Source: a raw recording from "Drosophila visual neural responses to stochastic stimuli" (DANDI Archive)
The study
The authors altered ion channel expression in single neuron types of the fly motion-detection circuit and asked how the timing of excitatory and inhibitory inputs sets the speed tuning of the direction-selective T4 and T5 cells. Mi4 is an inhibitory medulla input to T4.

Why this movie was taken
It is one of many recordings collected to measure visual responses of individual cell types, in control and manipulated flies. This is a female control (Mi4_GC6f, no manipulation listed); rec_15983306 has the same subject id. Mi4 neurons in the optic lobe of the living fly express GCaMP6f (brighter when calcium rises), imaged by two-photon at 930 nm. One fluorescence panel. The session used visual stimuli, but their type and timing in this clip are not stored. The clip is a 59.69 s excerpt (raw frames 6953-7732 of 10105), 4 raw frames averaged per frame, about 0.31 s apart if the stated 13 Hz is right (the series header says 3 Hz). No scale. Smoothed, fixed contrast, enlarged 2x. Stored frames appear already motion-corrected: black margins and jumps can be artefacts, and 15 strongly shifted raw frames were moved back. Horizontal stripes or uniform flicker are probably stray stimulus light. Bleaching was not corrected.

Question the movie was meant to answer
Does calcium in control Mi4 neurons change during a visual-stimulus session, and if so where and with what time course?

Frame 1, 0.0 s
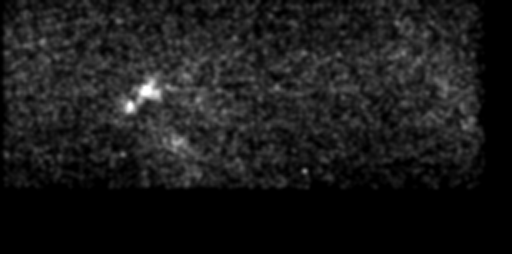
Mi4 neurons are columnar GABAergic cells of the fly medulla, roughly one per column, so the population tiles visual space. From other work, they receive ON-pathway signals, notably from L5, depolarise to local brightening with slow, sustained kinetics, and release GABA in layer M10 onto T4 dendrites. That inhibition arrives on one side of each T4 receptive field, and its delay relative to fast excitation from Mi1 and Tm3 helps set direction selectivity and preferred speed. In this unmanipulated female, GCaMP6f reports whether calcium in Mi4 neurites rises during the session, and so how this inhibitory input behaves before channels are altered.

At the start, calcium-dependent fluorescence is very uneven. Two adjacent compact spots are far brighter than anything else, a weaker patch lies near them, and only faint, patchy signal appears at the far end of the tissue, where the close-up resolves no clear terminals. The bright pair may be active Mi4 arbors or terminals in one or two columns, but high indicator expression or a non-neuronal bright structure would look the same in a single frame. Most Mi4 processes here are probably at low calcium, close to the noise. Only changes over time can separate activity from resting brightness.

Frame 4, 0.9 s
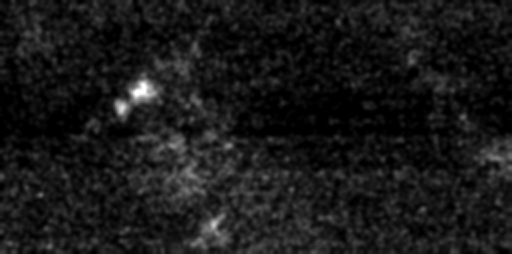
Mi4 neurons show no clear calcium event in this first second. The two brightest spots stay bright in every frame, and their small changes in outline are no larger than frame-to-frame variation. GCaMP6f signals from brief activity usually fade within several hundred milliseconds, so this persistence suggests either sustained calcium, which would suit Mi4's slow, maintained responses, or simply strong indicator expression. Modest changes in spots this bright could also be hidden by display clipping.

More Mi4 tissue is now visible: a patch beyond the weak one and another at the far end appear where the margins had been blank, so their arrival is a change in coverage, not activation. Together with the fainter patches, they hint at two separate rows of labelled arbors, possibly Mi4 terminals in different medulla layers. The background shifts in broad horizontal bands with sharp edges, cutting across tissue and empty areas alike, so it is probably stray stimulus light rather than calcium.

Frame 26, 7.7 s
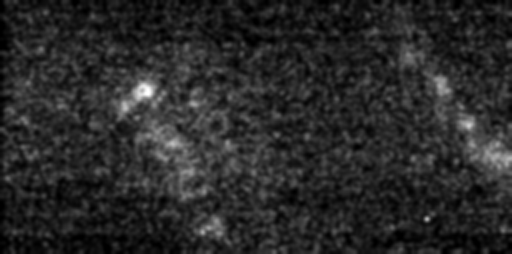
Mi4 arbors in the far row become brighter together, the first change that could be a calcium rise. They are faint until about 3 s, clearer by 4.3 s, and by 7 to 7.7 s they form a chain of separate patches, probably terminals of neighbouring columns within one medulla layer. Measured above the tissue beside it, the middle patch roughly triples and the edge patch about doubles. The near row's outer patch also gains, peaking near 4 s, so the change is shared by two separate sets of arbors and supports the earlier suggestion of two rows.

The rise begins as fine horizontal stripes appear at about 3 s and continues while they last. The stripes are probably stray stimulus light, so their arrival may mark a change in what the fly sees. They do not add the signal themselves, because the average light in the tissue between the rows hardly changes. A slow, maintained depolarisation across several columns would suit Mi4's known sustained kinetics and could prolong GABA release if these are output terminals, but the layer is not identified.

The bright pair fluctuates from frame to frame without a matching rise. A slight tilt or focus drift could still favour the far row. A return to baseline when the stripes stop would favour a visual response.

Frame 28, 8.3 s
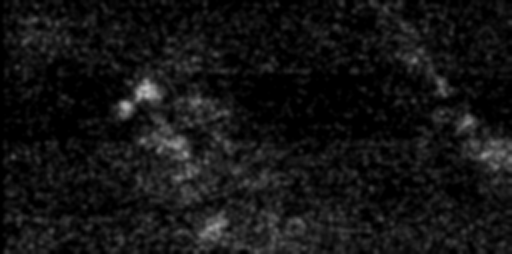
Mi4 arbors in the far row start to dim over this 0.6 s, just after the fine stripes that accompanied their rise have gone. Above the neighbouring tissue, the middle patch falls by about 30% and the patch above it by more, while the edge patch falls less. The background also drops sharply in a straight-edged band crossing tissue and empty areas alike, so loss of stray light explains the general darkening. It does not readily explain a loss that remains relative to the tissue alongside, although signals this near the display's black level are hard to compare.

A calcium fall beginning as the stimulus changes is therefore plausible, but it rests on two or three noisy frames. The row is still a chain of patches, strongest at the edge of the field, so its signal comes from labelled arbors and not from the light. The near row also remains, and a faint patch beside it shows within the dark band, probably more Mi4 neurite.

The smaller bright spot is distinct again, so its dimming at 7.7 s was probably noise or slight movement.

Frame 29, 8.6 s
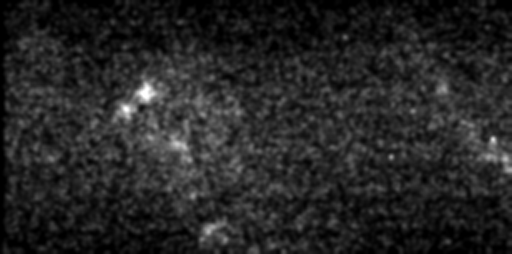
Mi4 neurons show no change here that can be confidently assigned to calcium. The bright pair looks stronger, with a more intense core in both spots, but the stripe that was dark around it at 8.3 s has filled with light, including the empty tissue beside it. Stray light therefore probably adds to the gain, and one noisy frame cannot show whether calcium also rose.

The far row is more informative: its separate patches fade and the one at the field edge shrinks to a few points, although the background around them has brightened. Less stray light cannot explain that loss. GCaMP6f can decay noticeably in 0.3 s, so a calcium fall is possible, but the near row thins too while the pair does not, and a slight movement or focus shift could produce this mixture. If the fading persists, it would weaken the earlier idea of sustained far-row calcium; if the patches return at once, noise or motion is more likely.

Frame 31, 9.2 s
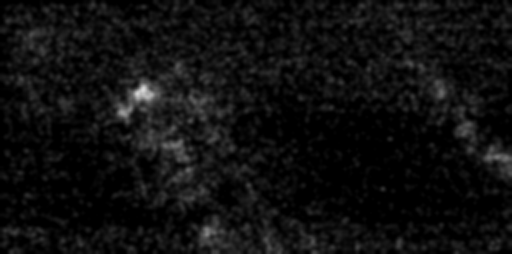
Mi4 arbors in the far row stay well below the level they held while the fine stripes were present. Their patches look more distinct again at 8.9 and 9.2 s because the background falls, but measured above neighbouring tissue the middle and edge patches remain about 40% dimmer than at 8.0 s, and the near row's outer patch has declined too. The fading at 8.6 s therefore looks partly like noise on top of a real, slower fall. A drop in calcium over about a second, after the stimulus changed, is plausible for GCaMP6f; what remains could be resting indicator.

The background drops abruptly by 9.2 s across a broad band that includes empty tissue, so stray light has probably fallen away. The bright pair dims modestly at the same time, which needs no loss of calcium to explain it.

In this darker view, the near row appears as a diffuse string of faint patches linking its weak patch toward the one at the field edge, probably low-signal Mi4 neurites across neighbouring columns. The tissue between the rows is almost dark. Mi4 axons are known to cross medulla layers, so here they are probably too thin, too dim or out of plane, and the visible signal comes mainly from the arbors.

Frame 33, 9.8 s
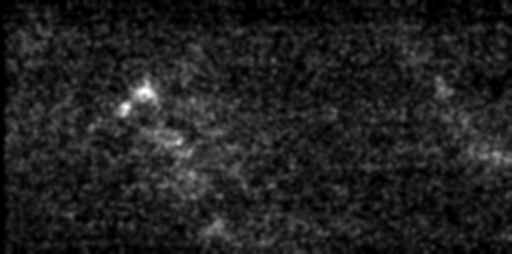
Mi4 neurons again show no calcium event that stands apart from the changing background. The near row's weak patch looks stronger at 9.5 s and ends with a small bright point at 9.8 s, but the nearly dark tissue between the rows brightens over the same 0.6 s, so stray light probably supplies much of the gain. The bright point is new in a single frame, so a local calcium rise in one arbor is possible but unproven.

The far row's middle patch loses its distinct outline while the end patches remain. With no coordinated change along either row, nothing here suggests a response shared by neighbouring columns. The bright pair holds its place and most of its brightness as stray light falls and returns, so its signal comes from the labelled tissue itself, as either high resting indicator or maintained calcium.

From other work, Mi4 arborises in both distal and proximal medulla layers, which could explain two rows, but which is which remains unknown.

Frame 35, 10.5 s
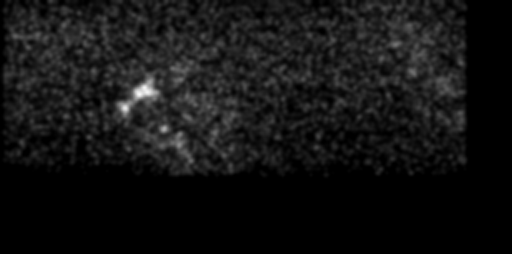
Mi4 neurons show no calcium event I can separate from noise and lost coverage. At 10.2 s the background drops across the field, including the tissue between the rows, yet the bright pair and both rows remain visible. Their signal therefore again appears to come from labelled arbors, not stray light, though whether from resting indicator or maintained calcium is still unresolved.

By 10.5 s the near row's outer patches and the far row's end have vanished only because blank margins cover them, so their loss is not a calcium fall. The pair stays in place, so the remaining view is still aligned, whether the brain moved or registration misplaced the frames.

The bright point seen in the near row at 9.8 s becomes a blunter patch, then a small point elsewhere beside a thin streak. Such quick rearrangement argues against one arbor holding raised calcium, and noise or a slight focus change is more likely. The remaining far row looks diffuse, with no coordinated rise.

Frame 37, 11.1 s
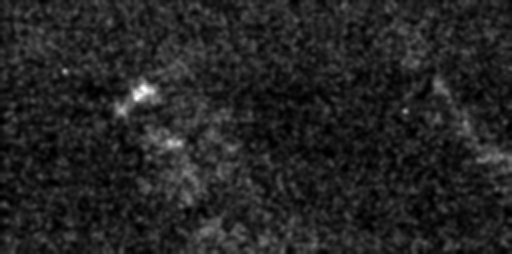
Mi4 arbors covered by blank margins at 10.5 s are back by 11.1 s: the near row's outer patches and the far row's end reappear as coverage returns, so their loss was indeed not a calcium fall. The dim band crossing the near row at 10.8 s spans empty tissue too, probably because blank and valid raw frames were averaged there.

The far row now forms a narrow, nearly continuous strand reaching the field edge, where it looked diffuse before. A calcium rise across neighbouring columns is possible, but the tissue probably moved less during averaging, which would sharpen resting arbors in the same way.

In the near row, the small point at 10.5 s is lost in diffuse signal at 10.8 s, then a compact double spot appears close by. Isolated points of similar size appear in otherwise empty tissue at 11.1 s, so such point-like signals are weak evidence for local calcium. The bright pair dims at 10.8 s and its larger spot recovers, showing no sustained change.

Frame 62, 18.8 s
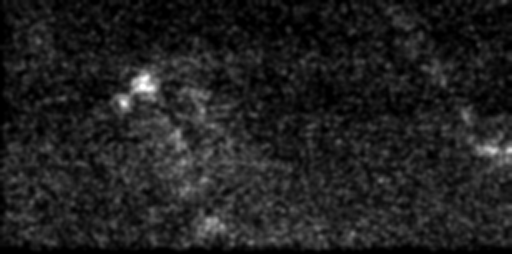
Mi4 arbors in the far row go through a second rise and fall. The middle and edge patches gain sharply by 11.7 s, form a chain of distinct patches by 13.5 s with the edge patch brightest, and stay high to about 17 s. The upper patches then drop to less than half by 18.2 to 18.5 s, the middle patch halves by 18.5 s, and the edge patch falls less. The near row's outer patch, well away from the bright pair, follows a similar course, while the pair barely changes on average.

The fine stripes return at about 12.9 s and vanish at about 17.5 s, so the bright period largely coincides with them again, although the first gain comes about a second before they are visible. The tissue between the rows does not brighten on average, so stray light does not supply the signal. A rise lasting several seconds across neighbouring columns, tied to a second change in stimulus light, would suit sustained Mi4 depolarisation driven by what the fly sees.

Movement remains a limit. At 18.8 s a blank margin shows the image was displaced, so fine details of the fade there are unreliable, but the upper patches had already dimmed in the frames before it.

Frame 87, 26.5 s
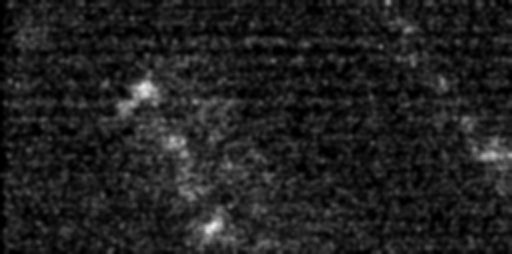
Mi4 arbors in both rows dim and then recover, a third bright period. By 21 to 22.5 s the far row is reduced to faint traces and a weaker edge patch, and the near row's outer patch has fallen to about half its earlier level. By 24.0 s the far-row chain and the outer patch are both strong again. The middle patch has about doubled above the neighbouring tissue, whose average brightness stays nearly constant, so added stray light is an unlikely cause. The bright pair does not rise.

The recovery starts as the fine stripes return at about 22.8 s and is mostly complete about 1 s later. The earlier bright periods also largely matched striped intervals, which began roughly 10 s apart, so a repeating stimulus driving slow, sustained Mi4 depolarisation across several columns is now a good explanation. Which part of the stimulus raises calcium cannot be told, because its content is not stored.

Within the bright period the arbors fluctuate separately: the far row is a nearly continuous strand at 25.2 s and breaks into dimmer points by 26.5 s, while the near row's outer patch is at its strongest. Single-frame noise and slight focus changes are at least as likely as layer-specific calcium.

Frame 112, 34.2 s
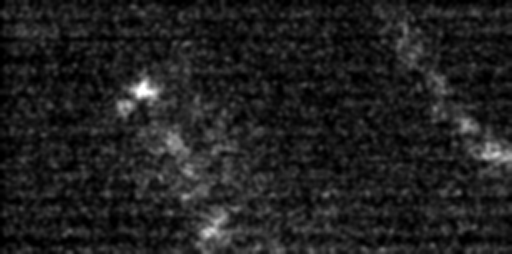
Mi4 arbors in both rows dim for several seconds and then recover, closing another cycle. The near row's outer patch weakens by 27.7 s. The far row is still a soft chain then, but after the fine stripes vanish near 28 s it falls to faint traces, apart from its persistent edge patch, and stays low to about 32 s. The stripes return at about 32.9 s; a thin strand is visible then and a chain of distinct patches by 34.2 s, while the tissue between the rows stays dark, so stray light does not explain the gain.

The striped intervals begin near 3, 13, 23 and 33 s, and the far row and the outer patch have been brighter in each of them than in the gaps between. That repeated match favours a stimulus-driven rise, with calcium climbing over about a second and held for several, as expected of Mi4's sustained responses.

The bright pair shows no such cycle and stays compact at 30.2 s while the far row is faint, so general blur cannot explain the fade. The pair also dims and softens at 31.7 s, and its larger spot brightens by 34.2 s, so movement or focus may still add to individual frames.

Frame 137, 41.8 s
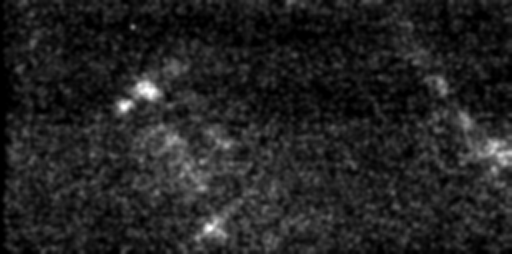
Mi4 arbors in the far row complete a fourth bright period and fade. The row stays strong to about 37.8 s, when the fine stripes vanish, then its middle patch halves within about a second and the row is faint from 38.8 to 41.5 s. At 41.8 s distinct patches and a stronger edge patch reappear, with a compact point in the near row's outer patch, but in the far row this is a single frame and the stripes have not returned, so it does not yet establish a recovery.

Over four cycles the far-row patches and the near row's outer patch have averaged about 35 to 45% brighter while stripes are present than in the gaps. This is good evidence that Mi4 calcium follows the alternating stimulus, with the slow, maintained course expected of these cells.

A focus change locked to the stimulus is less likely, because the bright pair keeps the same sharpness and position on average in both conditions and its brightness differs by only about 2%. It is not excluded for each frame: the pair dims at 36.6 s while the row is strong and recovers by 39.4 s while it is faint, and another faint patch, probably Mi4 neurite, emerges beside the pair, as a small tilt could produce.

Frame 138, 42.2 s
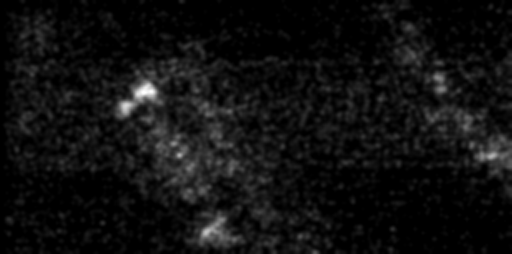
Mi4 neurons show no separable calcium event in this single step, which mainly tests the recovery that began at 41.8 s. The background falls to near black in straight-edged bands crossing tissue and empty areas alike, so stray light has probably dropped. The near row's outer patch nevertheless stays bright and even looks broader, and the far row's upper arbors remain visible, so these signals come from labelled Mi4 arbors.

The recovery is less secure elsewhere in the far row. Its middle patch becomes diffuse, and the edge patch shrinks to a short, compact core with a weak surround. Lost stray light could remove part of that surround, and noise or slight movement could rearrange the rest. A calcium fall this fast is possible with GCaMP6f, but one frame cannot establish it, and it would sit poorly with a slow, sustained rise. The bright pair barely changes, so the fourth candidate cycle remains unconfirmed.

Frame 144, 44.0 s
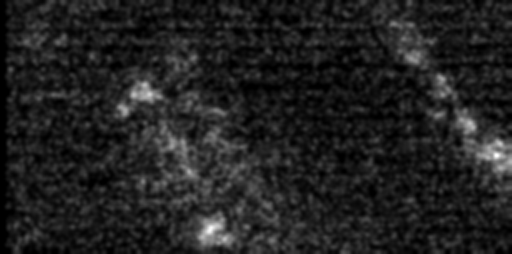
Mi4 arbors in the far row brighten together in the best-resolved candidate calcium rise so far. The row is at its faintest at 43.1 s, then gains in each of the next three frames, and by 44.0 s its patches form a distinct chain of probable terminals in neighbouring columns. The tissue between the rows brightens far less, so stray light cannot explain the gain. The recovery noted at 41.8 s did not hold, so the rise really begins after 43.1 s.

A climb over about 0.9 s is plausible for GCaMP6f following a maintained Mi4 depolarisation. The chain is again strong about 10 s after 34.2 s, and fine background stripes return at 42.8 s, just before the rise, as they vanished when the row faded near 38 s. Both fit a stimulus-driven response, though stimulus timing is unknown.

The bright pair dims as the far row gains, as at 36.6 s, so a tilt or focus shift remains a serious rival. The near row's outer patch fluctuates and recovers without the same steady climb.

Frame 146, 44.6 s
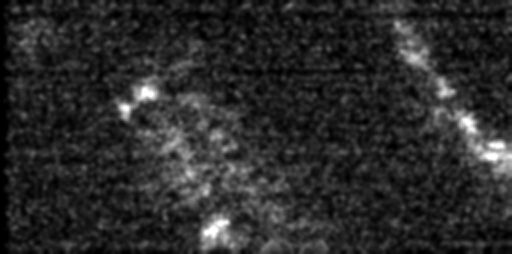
Mi4 arbors in the far row keep climbing over this 0.6 s, beyond any level reached earlier in the recording. The middle patch gains about 60% between 44.0 and 44.6 s, to nearly twice its highest earlier frame, and the uppermost patches do the same, while the edge patch gains about a third. The near row's outer patch also reaches a new high, and the diffuse near-row neurites, which had stayed nearly flat, brighten by roughly 40%. A large calcium rise shared by arbors in both rows is the simplest reading, and at output terminals it would mean more GABA release, but 0.6 s says nothing about its duration.

The fine stripes are weaker in some of these frames but have not gone, so the rise still falls inside a striped interval like the previous four. It is much larger than those, so the repeating stimulus alone does not account for its size.

The larger bright spot does not brighten, while the smaller one recovers and separates at 44.6 s. Steadier tissue or better focus could sharpen several arbors at once, but a simple gain in focus or laser light should also have raised the larger spot.

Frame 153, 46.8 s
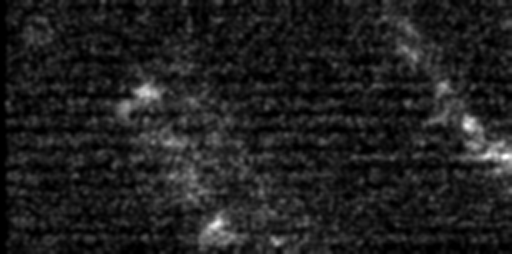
One Mi4 arbor in the near row gives a brief, local flare on top of a raised level in both rows. Its weak patch becomes compact and bright at 44.9 s, stays so at 45.2 s, is diffuse by 45.5 s and is back near its usual level by 46.2 s. Such a fast rise and sub-second decay is possible for GCaMP6f, but would be unusually brief for Mi4's sustained responses. In the same two frames, the far row's edge patch thins while the patches just inside it strengthen, and the edge patch recovers as the flare ends. This linked exchange between distant arbors makes a small tilt or focus shift a likely cause.

The far row then settles below its peak without returning to baseline. Its upper patches weaken from 45.5 s and are dimmer by 46.8 s, and the middle patch holds at about twice its level in the earlier gaps between bright periods. The near row's outer patch stays high as well, while the diffuse near-row neurites drop back. The bright pair also softens by 46.8 s, so drift may add to the late dimming. Calcium in the far row therefore remains raised, which fits a prolonged depolarisation better than a one-second event.

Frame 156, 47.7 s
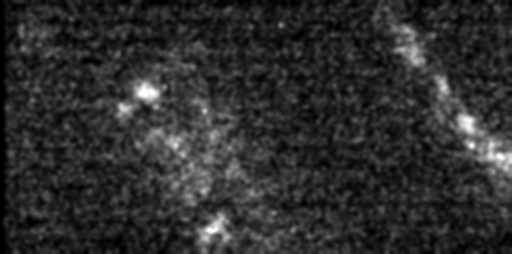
Mi4 arbors in both rows brighten again, reversing the fade seen at 46.8 s. The far row's upper patches gain by 47.1 s and again by 47.4 s, and by 47.7 s the row is a nearly continuous strand across several columns. The near row's diffuse neurites also strengthen, most clearly by 47.4 s, although their individual points rearrange from frame to frame. The tissue between the rows stays dark through 47.4 s, so stray light cannot explain the early gain, but a more even background may add to the last frame.

A shared calcium rise over about 0.9 s is plausible for GCaMP6f. However, the bright pair sharpens by 47.1 s and its larger spot then intensifies, while the near row's outer patch changes shape more than brightness, so recovery of focus after a brief drift explains much of this equally well. The fade at 46.8 s therefore looks like a short dip within a longer period of raised far-row signal, which still coincides with the striped stimulus light.

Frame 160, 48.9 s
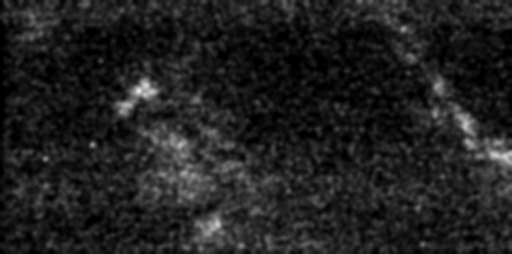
Mi4 arbors in the far row fade just after the fine stripes stop at about 48 s, and the loss spreads unevenly along the row. The uppermost patches are still distinct at 48.0 s, turn diffuse at 48.3 s and lose about half their signal by 48.9 s, while the middle and edge patches fall by roughly a third. The first loss comes as the background brightens, so reduced stray light cannot explain it, although a darker background probably adds to the later dimming.

A decay over about a second is plausible for GCaMP6f as Mi4 depolarisation eases, and its timing matches the falls after earlier striped intervals. The fall is only partial: the middle patch is still more than twice as bright as in the previous gaps without stripes. The strong rise that began near 43.5 s has therefore lifted the whole row, with the stimulus-linked change riding on top.

Focus remains a rival for the finer detail. A faint thin process, probably Mi4 neurite, appears beside the bright pair at 48.3 s just as the upper patches blur. The pair is softer by 48.9 s, and the near row's outer patch, compact until 48.6 s, dims abruptly. The diffuse near-row neurites also weaken.

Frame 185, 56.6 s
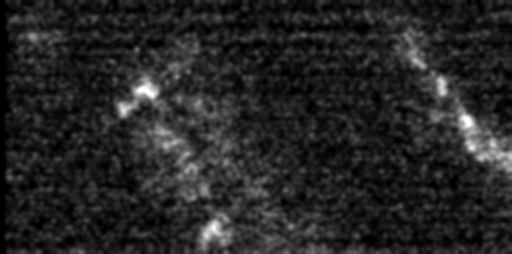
Mi4 arbors in the far row stay far above their earlier gap levels and then rise again. Between 49 and 52 s, without stripes, the uppermost patches are faint, but the middle arbor remains about three times as bright as in the gaps before 43 s, with one brief peak at 51.4 s. From 52.9 s the middle arbor climbs to its highest sustained level, where it holds through 56.6 s. The uppermost patches nearly double by 54 to 55 s, and the near row's outer patch and diffuse neurites strengthen too.

The fine stripes return at about 53 s, so this is a sixth interval in which striped stimulus light and brighter Mi4 arbors coincide. A rise over about a second, held for several seconds across neighbouring columns, suits sustained Mi4 depolarisation. The middle arbor's first gain at 52.9 s falls just before the stripes are fully visible, so the exact lag is uncertain.

The bright pair also brightens by 55.4 s, though much less than the far row relative to its earlier level, so better focus may contribute. It cannot easily explain a raised level that has now lasted over ten seconds in the far row while the pair has gained only about a tenth.

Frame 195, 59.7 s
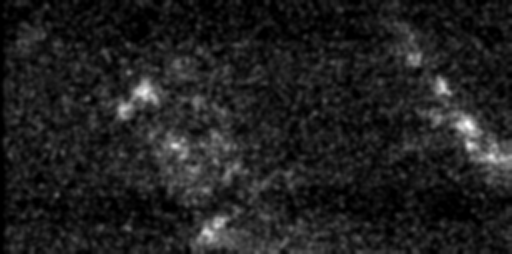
Mi4 arbors in the far row end the clip with a partial, shared decline after the fine stripes stop at about 58 s. From 57.2-57.8 s to 59.1-59.7 s the uppermost patches lose nearly half their signal, and the middle arbor, the edge patch and the near row's outer patch each lose about a fifth. The timing matches the falls after the earlier striped intervals, so calcium easing as the stimulus changes is plausible. The larger bright spot dims by a similar fifth this time, however, so a slight tilt or focus change probably contributes, and this last fall is weaker evidence than the earlier ones.

Stray light falls in broad bands at 58.2 and 58.8 s, but the upper patches are still weak at 59.1 s, after the background has partly recovered, so lost light does not explain the whole dip. One near-row arbor shows a recurring compact spot, too variable to call a response.

The far row does not return to its early baseline. Its middle arbor ends at more than twice any average it reached in the bright periods before 43 s, so the step up near 44 s has lasted about 15 s. That could be maintained Mi4 depolarisation or a lasting shift of these arbors into the imaging plane.

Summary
Mi4 neurons are columnar GABAergic cells. From other work, their slow, sustained responses to brightening inhibit T4 dendrites and help set direction selectivity and speed tuning. Here GCaMP6f marks two rows of probable Mi4 arbors, perhaps in different medulla layers, and a compact bright pair beside the near row.

Two changes dominate. First, the far row and the near row's outer patch brighten and fade in a cycle of about 10 s. They are bright near 3-8, 13-17.5, 23-28, 33-38, 43-48 and 53-58 s, and dimmer between. These periods match intervals of fine horizontal stripes, probably stray stimulus light. Over the first four cycles these arbors averaged about 35-45% brighter with stripes than without, while the bright pair, the diffuse near-row neurites and empty tissue showed no such gain.

Second, from 43.1 s the far row climbed well beyond any earlier peak within about 2 s and never returned to its old baseline. Compared with 20-43 s, its middle arbor averaged about three times brighter from 45 s to the end, the upper patches about twice, the edge patch 1.5 times and the near row's outer patch 1.7 times, against about 1.1 times for the bright pair. The stripe-linked cycle continued on top.

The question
Yes, with limits. Fluorescence consistent with calcium changes in Mi4 arbors, mainly along the far row and in the near row's outer patch. It climbs over about a second as the stripes begin, is held for several seconds, and falls over about a second after they stop. That course fits sustained Mi4 responses. It is probably a visual response, because the stripes appear to mark alternating stimulus conditions of about 5 s each, but the stimulus itself is not stored, so neither its content nor the sign of the response to brightening is known.

Stray light does not supply the signal, since it was measured against tissue in the same lines. Stimulus-linked focus change is unlikely, because the bright pair kept its position, sharpness and brightness across the cycle. It cannot be excluded without a calcium-independent marker. The step near 44 s has no known trigger.

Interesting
1. Arbors differ: the far row and the outer patch follow the stimulus cycle, the diffuse near-row neurites did not before 43 s. Input and output compartments may differ, or only some columns may be stimulated. Confidence that the difference is real is moderate, in its cause low. Mapping receptive fields in both layers with co-expressed tdTomato would test it.

2. The lasting step near 44 s could be a change in the fly's state, a lasting change in drive, or tissue moving into plane. Confidence in the step is high, in calcium as its cause moderate. A red reference marker, volumetric scanning and behaviour tracking would separate these.

3. The bright pair ignores the stimulus cycle. It could be Mi4 arbors with high indicator expression or a non-neuronal structure; clipping may hide small changes. Its identity is unknown. An anatomical stack, a membrane marker and a GCaMP-negative control would identify it.

